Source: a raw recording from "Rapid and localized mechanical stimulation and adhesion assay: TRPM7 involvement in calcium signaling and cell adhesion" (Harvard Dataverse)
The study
The authors built a device that vibrates a soft gel with a glass probe beside a single cultured human umbilical vein endothelial cell (HUVEC), and image intracellular calcium. One series varies the gel coating; the other compares siRNA against the ion channel TRPM7 with non-targeting siRNA.

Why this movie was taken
It is one of many recordings, collected because cells vary, and was not selected for what it shows. This cell belongs to the non-targeting siRNA control group (electroporated 2 days earlier), on a fibronectin-coated 20 kPa polyacrylamide gel at 37 C. Left: DIC. Right: same field, YPet/ECFP ratio of the Cameleon FRET sensor; higher means more calcium (blue <=1.5, cyan 2.0, green 2.7, yellow 3.7, red >=5). Brightness follows sensor fluorescence; colour in dim areas is unreliable. 40x widefield, about 0.4 µm per pixel (inferred). 29 unevenly spaced frames over 543 s: frames 1-5 every 30 s (0-120 s), a gap, frame 6 at 242 s, then about 5-10 s intervals to 423 s, then 30 s. The stimulus (about 207 Hz, brief, 6 µm from the cell edge) falls in the gap; it is not filmed and the probe position is not logged. Channels are smoothed and background-subtracted; no bleach or drift correction.

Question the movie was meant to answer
Does the calcium ratio in this control cell differ before and after the vibration, and if so, where and for how long?

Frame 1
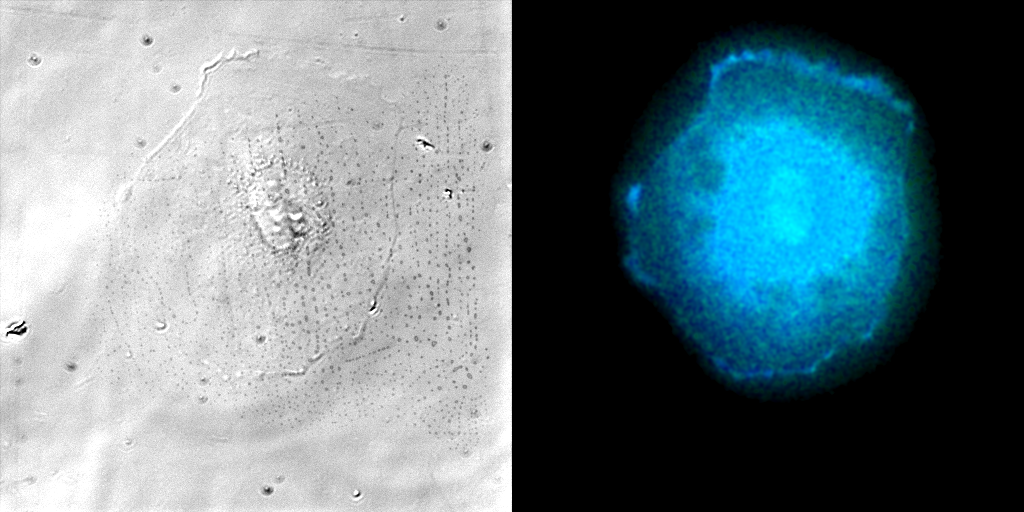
This is a single endothelial cell, of the type that lines blood vessels, spread thinly on fibronectin over a soft gel. Its integrins grip the fibronectin and link it to actin, so gel movement can pull on the cytoskeleton and membrane. In endothelial cells generally, such force can open calcium-permeable channels, TRPM7 being one candidate, and calcium can also be released from the ER through IP3 receptors; pumps then return it to a low resting level. Non-targeting siRNA should leave TRPM7 intact, so the later vibration tests the normal response.

The cell now looks at rest and well attached. It spans over 100 µm, with a thickened centre holding the nucleus and a collar of granular organelles, surrounded by a flat lamella. Raised, folded margins, strongest along the upper edge, are probably membrane ruffles, and they hold enough sensor to stand out from the thin lamella. The Cameleon ratio is low, roughly 1.7 to 2, across the well-labelled cell body, with no local hot spot or wave. It is marginally higher over the nuclear region, which may reflect thickness or sensor environment rather than calcium. One frame cannot show whether this baseline is steady; the next four, also before the stimulus, will.

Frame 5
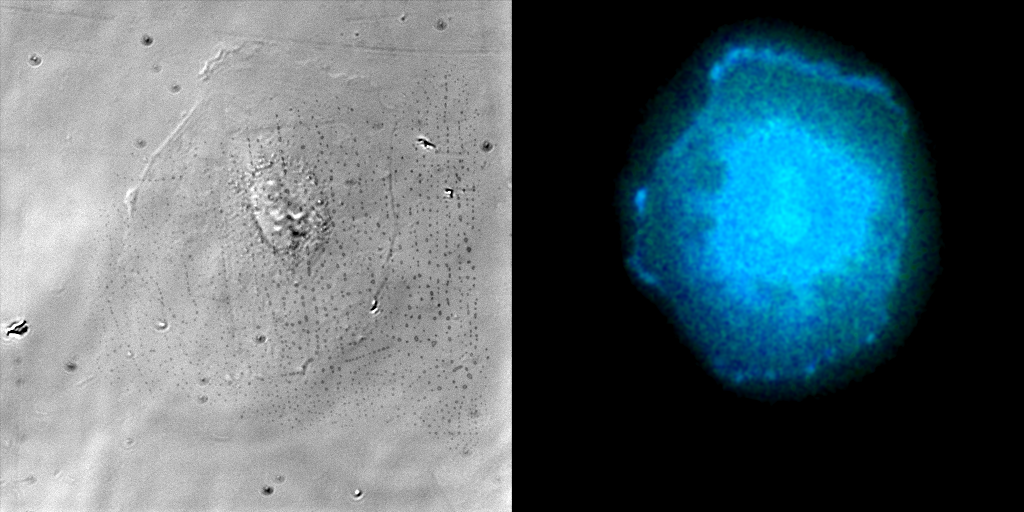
The cell holds its calcium steady while its edge keeps remodelling. By the 30 s schedule this fifth frame is really at 120 s, so the baseline covers two minutes. Across the well-labelled body the Cameleon ratio stays near 1.85-1.9, drifting by less than 1%, with no wave or spreading rise, which suggests that leak into the cytosol and pump removal are in balance. The slightly higher ratio over the nucleus also persists, so it is not a brief calcium event.

The margins change gradually. The fold along the lower edge breaks from a nearly continuous ridge into separate spots and fades, while the upper ruffle becomes smoother. The margins of the left flank and the upper right draw in by about 2-3 µm over the two minutes, the left-flank fold moving with its margin. This fits ruffles collapsing and being carried back by retrograde actin flow, with slow local retraction, although actin is unlabelled here. The spread area falls by only about 1%, so the cell as a whole is not letting go. Because this precedes the vibration, similar edge movement afterwards would not by itself indicate a response.

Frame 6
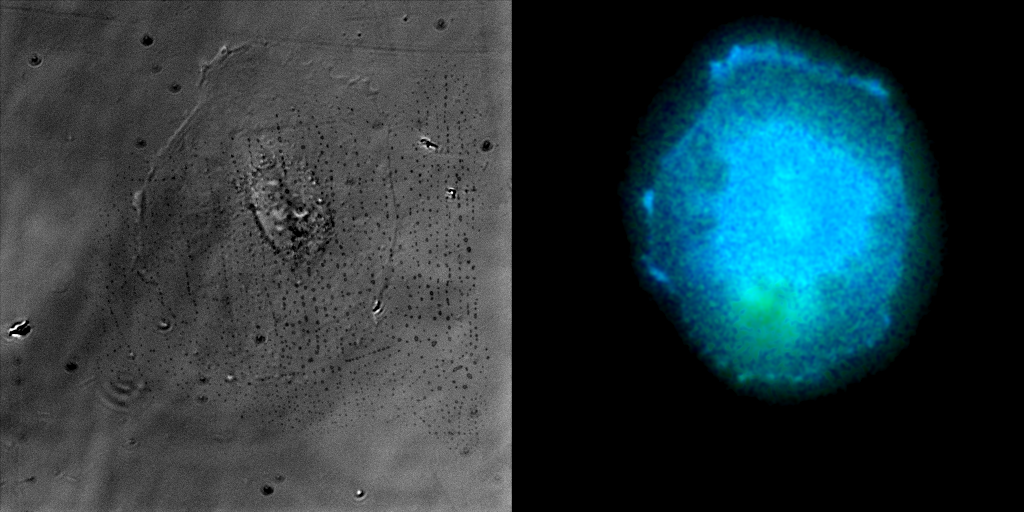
The cell now has a local rise in the Cameleon ratio, its first clear departure from the two-minute baseline. By the schedule this is 242 s; imaging resumes as soon as the probe has vibrated and been lifted, so the rise is probably only seconds old. A patch some 20-30 µm across, centred roughly 25-30 µm inside the lower margin, reaches about 2.1-2.2 against a baseline near 1.85, while the nucleus and the far lamella have not moved. Buffers and pumps confine calcium near its source, so this suggests local entry through membrane channels, ER release or both; this frame cannot separate them. In earlier work with this kind of device, most untreated HUVECs responded across the whole cell and about a fifth only near the probe, and chelating extracellular calcium abolished most responses (PMC3203865). Entry through force-opened channels is therefore a good candidate, though the patch does not itself mark where the probe was. The fringes beyond the lower-left margin look like out-of-focus debris and do not locate it either.

The lower-left margin and its fold have moved inward by up to 3 µm across the gap, somewhat faster than before, and the upper ruffle is more broken. The cell stays spread, without gross detachment.

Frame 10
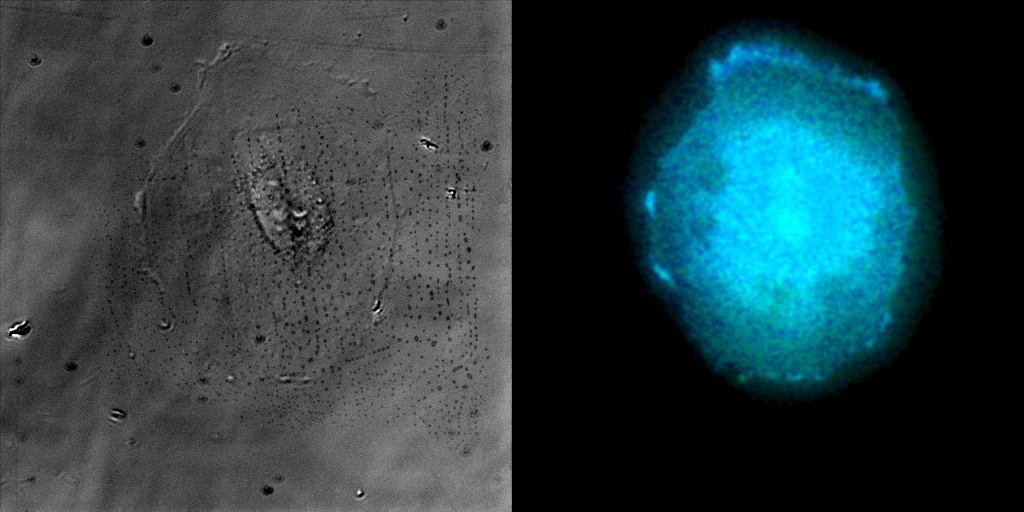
The cell's calcium rise first grows and spreads, then evens out (247-273 s by the schedule). By 253 s the patch has widened to about 40 µm and reached the lower margin, with a ratio near 2.15-2.25, and the cell-wide average keeps climbing, so the source still delivers calcium for about 10 s after the rise is first seen. Elsewhere the rise arrives later and smaller with distance: it peaks by about 247 s within 10 µm of the centre and at about 263 s at 30-40 µm, and is still climbing beyond 75 µm at 273 s, shrinking from about 0.3 ratio units to 0.04. Such delayed, attenuating spread fits diffusion through cytosolic buffers (about 40 µm²/s for calcium in oocyte extract, PMC9941478), perhaps helped by weak IP3-driven release. A strongly regenerative wave would have kept its height.

By 273 s the patch is down to about 1.98, but the cell average has dropped only slightly. At this stage the patch therefore falls mainly because calcium redistributes, with clearance by pumps and ER uptake still slow.

A refractile bead on the lower margin shows a higher ratio, near 2.8 at 253 s; it may be a thin fold with its own calcium microdomain, but it is dim and uncertain. A short fold re-forms at the lower edge, although similar turnover preceded the vibration.

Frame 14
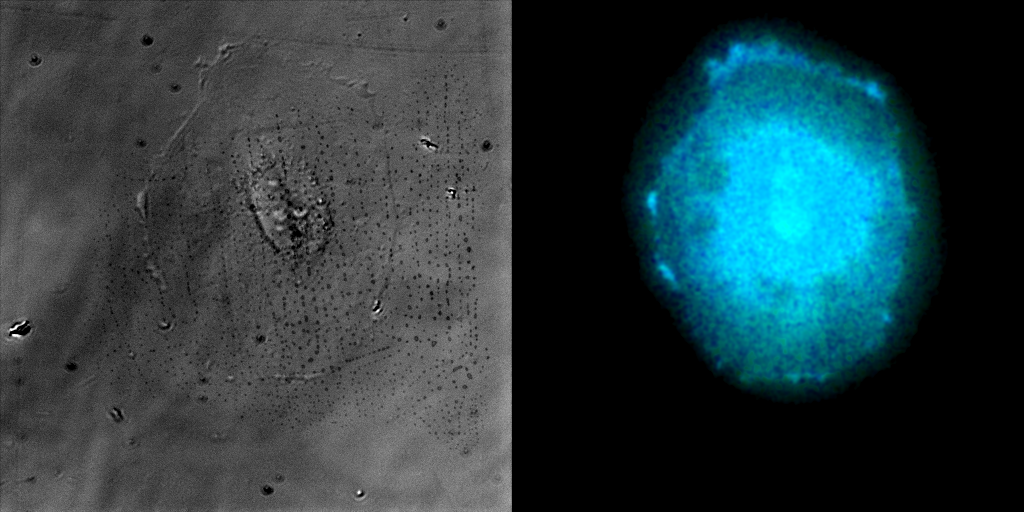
The cell holds a small, nearly cell-wide calcium elevation; it has not yet recovered. Over this interval (283-313 s by the schedule) the old patch levels off at about 1.94-1.95, hardly above its surroundings, while the cell body sits near 1.92, about 0.05 above its resting value, and barely falls for 30 s. The nuclear region has risen by the same small amount, keeping its baseline excess, so calcium has reached the whole cell without a separate nuclear signal. A level that stalls like this means removal is slow or nearly matched by continuing low entry or release; a small store-operated entry would look the same. No second peak crosses the cell, which argues against oscillating store release so far.

The bead on the lower margin is high again at 283-293 s, near 2.5, then fades; in such dim signal this may be ratio noise rather than calcium.

The cell stays spread. The lower-edge fold lengthens and the lower-left fold thickens, while the lower-left flank is drawing in at about 2 µm per minute, faster than during the baseline. Calcium can activate myosin through myosin light-chain kinase, so a link is possible, but the retraction began before the vibration and cause is unproven.

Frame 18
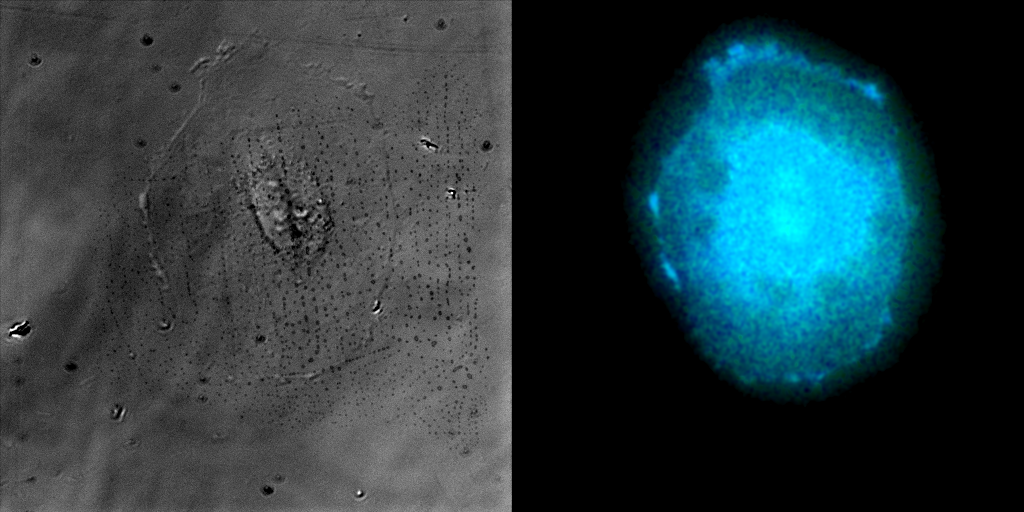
The cell is clearing its residual calcium slowly and is close to rest, but not yet there. Over this interval (323-353 s by the schedule) the last local excess between nucleus and lower margin nearly disappears, leaving the cell body at a Cameleon ratio of about 1.90-1.91, still about 0.04 above its resting level. About 110 s after the rise was first seen, what remains is therefore a shallow, even elevation, which pumps and ER uptake are probably bringing down against leak and any small continuing entry. With no second peak, any channels or stores that opened did not fire again. The nuclear region keeps its slight baseline excess.

The margin goes on remodelling. The two left-flank folds move inward by a micrometre or two, the lower one drawing out into a thinner ridge, while the upper-left ruffle reorganises and the lower-edge fold shortens again. Because calcium is still slightly raised, this interval cannot show whether the turnover depends on it, though the baseline turnover did not need a visible rise.

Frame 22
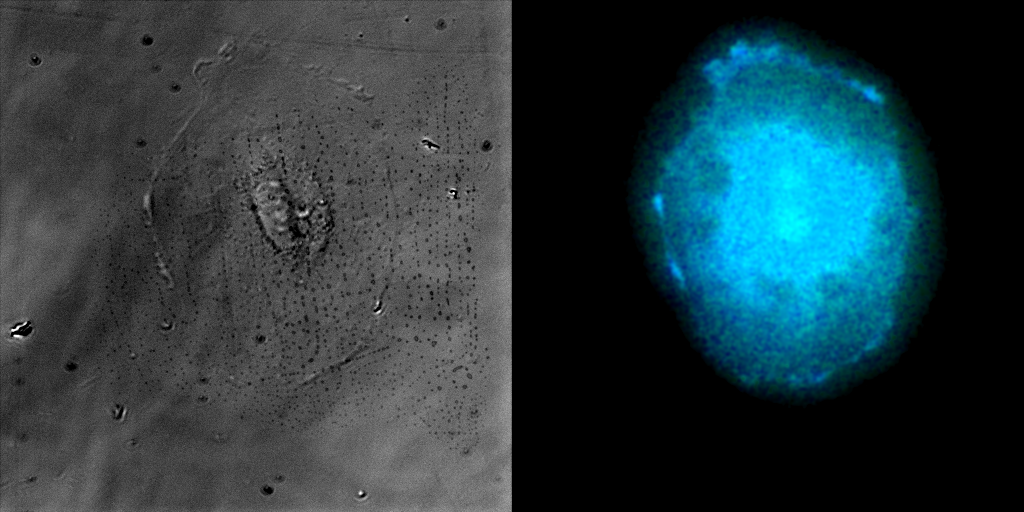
The cell continues its slow return to calcium rest, with no late or secondary peak. By the schedule this frame is at 393 s, some 150 s after the rise was first seen. The cell body drifts from about 1.90 to 1.89, leaving about 0.03 of the shallow cell-wide elevation, and the patch that had risen no longer stands out. In other endothelial cells, strong ER depletion often triggers store-operated entry and a plateau lasting minutes. Nothing that large appears here; the low, slowly falling tail could be a weak version of it, or simply slow removal of calcium that had spread, and the ratio alone cannot separate these.

The margin keeps turning over. On the left flank, the two folds shift inward by about a micrometre and a thin ridge now joins them, so the margin there is probably gathering into one continuous fold as it draws in. The upper-left ruffle rounds into a loop and the lower-edge fold straightens and extends along the lower-right margin. The cell shows no sign of losing its overall grip on the fibronectin.

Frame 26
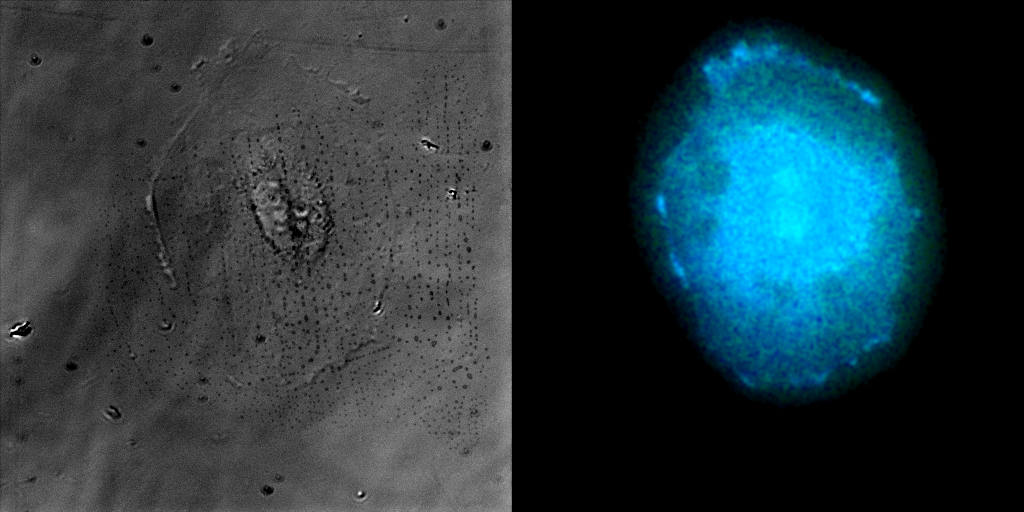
The cell completes its return to calcium rest, about 210 s after the rise was first seen (this frame is at 453 s by the schedule). The shallow cell-wide elevation shrinks from about 0.02 to 0.01 ratio units, close to slow drift, and the Cameleon ratio is again about 1.87 across the body. The earlier patch is level with its surroundings and the slight nuclear excess persists. Any late calcium entry has therefore stopped or is fully matched by pumps.

The margin continues to change. The loop in the upper-left ruffle shrinks step by step into small irregular folds, the left-flank folds become a more continuous ridge, and the straight lower-edge fold turns wavy. These changes build up across the interval, so the longer final step of 30 s need not mean faster remodelling. The left flank draws in more slowly than it did just after the vibration. Actin-supported folds are probably still collapsing and re-forming, as before the vibration, while the cell stays spread and attached.

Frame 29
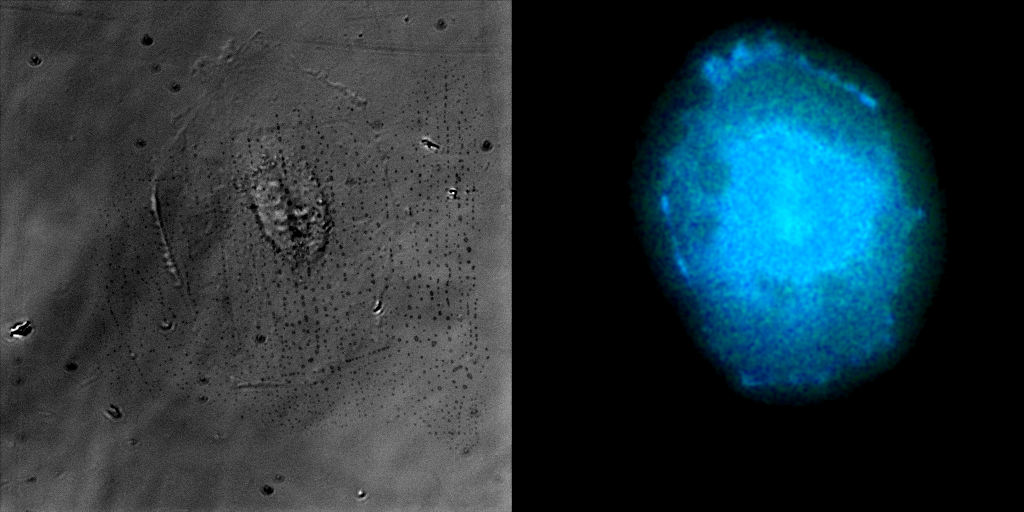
The cell ends the recording at its resting calcium level, about 300 s after the rise was first seen. The Cameleon ratio is about 1.86 across the body, with the same slight nuclear excess and nothing left of the patch. So this control cell did differ after the vibration: a modest local rise that peaked within about 10 s of being seen, evened out into a faint cell-wide elevation, and faded over about three minutes. Its start lies in the unfilmed gap, but because the rise was still growing when imaging resumed, its main peak was probably caught. One cell cannot show whether the vibration caused it, or whether TRPM7 or the ER supplied the calcium.

The margin still turns over. The wavy fold at the lower edge flattens along its right part, where its sensor signal fades, while a straight ridge sharpens further left. The left-flank ridge moves inward by a micrometre or two, and the upper-left ruffle flattens. Over the whole recording the left flank has drawn in by roughly 10 µm and the upper right by about 7 µm, while the top-left and lower-right margins advanced by 4-5 µm. The cell is thus slowly reshaping, with its area down about 5%, but it remains spread and attached.

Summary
This endothelial cell grips fibronectin through integrins linked to actin, so gel movement can strain its membrane and cytoskeleton. Channels or ER stores can then raise calcium, and pumps restore it. During the baseline (0-120 s), the Cameleon ratio stays near 1.85-1.9 while marginal folds, probably ruffles, break up and the left and upper-right margins draw in slightly. At 242 s, the first view after the vibration, calcium is raised to about 2.1-2.2 in a patch some 20-30 µm across, between the nucleus and the lower edge. The rise grows until about 247-253 s, widens to about 40 µm and reaches the lower margin, then arrives later and weaker with distance, as diffusion through buffers would give and a strong regenerative wave would not. By 283-313 s it has evened out into a cell-wide elevation of about 0.05. Local contrast is nearly gone by 353 s, but the shallow elevation fades only by about 420-450 s; the cell is then at rest until 543 s. Throughout, folds break and join, the left and upper-right margins retract and the top-left and lower-right margins advance, but the cell remains spread and attached.

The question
Yes, modestly. Before the vibration the ratio is steady near 1.85-1.9; after it, a patch between the nucleus and the lower margin reaches about 2.1-2.2. The frame labelled 97 s (242 s by schedule) catches it growing and the next two (247 and 253 s) show it at its largest. The patch loses most of its height within about 30 s, mainly by spreading, and a faint cell-wide elevation lasts about three minutes. The third of the cell farthest from the patch rises by about a quarter as much as the nearest, so if the probe was on the patch side this counts as a local response by the rule used in earlier work with this kind of device, where about a fifth of untreated cells were local and most were global (PMC3203865). Another control in this series (2011-01-06, cell 6) rose across the whole cell from about 1.8 to 4.7, so control responses vary widely. The onset is hidden in the gap. Without the probe position or an unstimulated control, this movie cannot show that vibration caused the rise, nor whether TRPM7 or the ER supplied it.

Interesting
First, the patch fell by more than half while the cell average hardly dropped, so early recovery looks like redistribution and true clearance came later. This suggests a small source, active for at least 10 s after imaging resumed, that never recruited regenerative IP3-receptor release. I am fairly confident of the spread, but less so of the slow tail, because another cell in the series (TRPM7 siRNA, 2011-05-11 cell 1) drifted by a similar 2% without a local rise. Faster imaging, with calcium-free medium, ER depletion or IP3-receptor block, would test the source.

Second, the left flank drew in by roughly 10 µm. It was retracting before the vibration at 0.4-0.9 µm per minute, did so at about 1.5-2.3 µm per minute in the 90 s after imaging resumed, and slowed to about 0.7-1 µm per minute as calcium returned to rest. Calcium-driven myosin contraction, direct gel strain or chance are all possible; the movement is clear, the link is a guess. Myosin inhibition and unstimulated controls would help.

Third, the ratio over the nucleus was slightly higher throughout and rose in parallel with the rest of the cell. This could be higher nuclear calcium, but sensor environment or background subtraction is as likely, so confidence is low. Confocal imaging with a nuclear-targeted sensor and in-cell calibration would separate these.

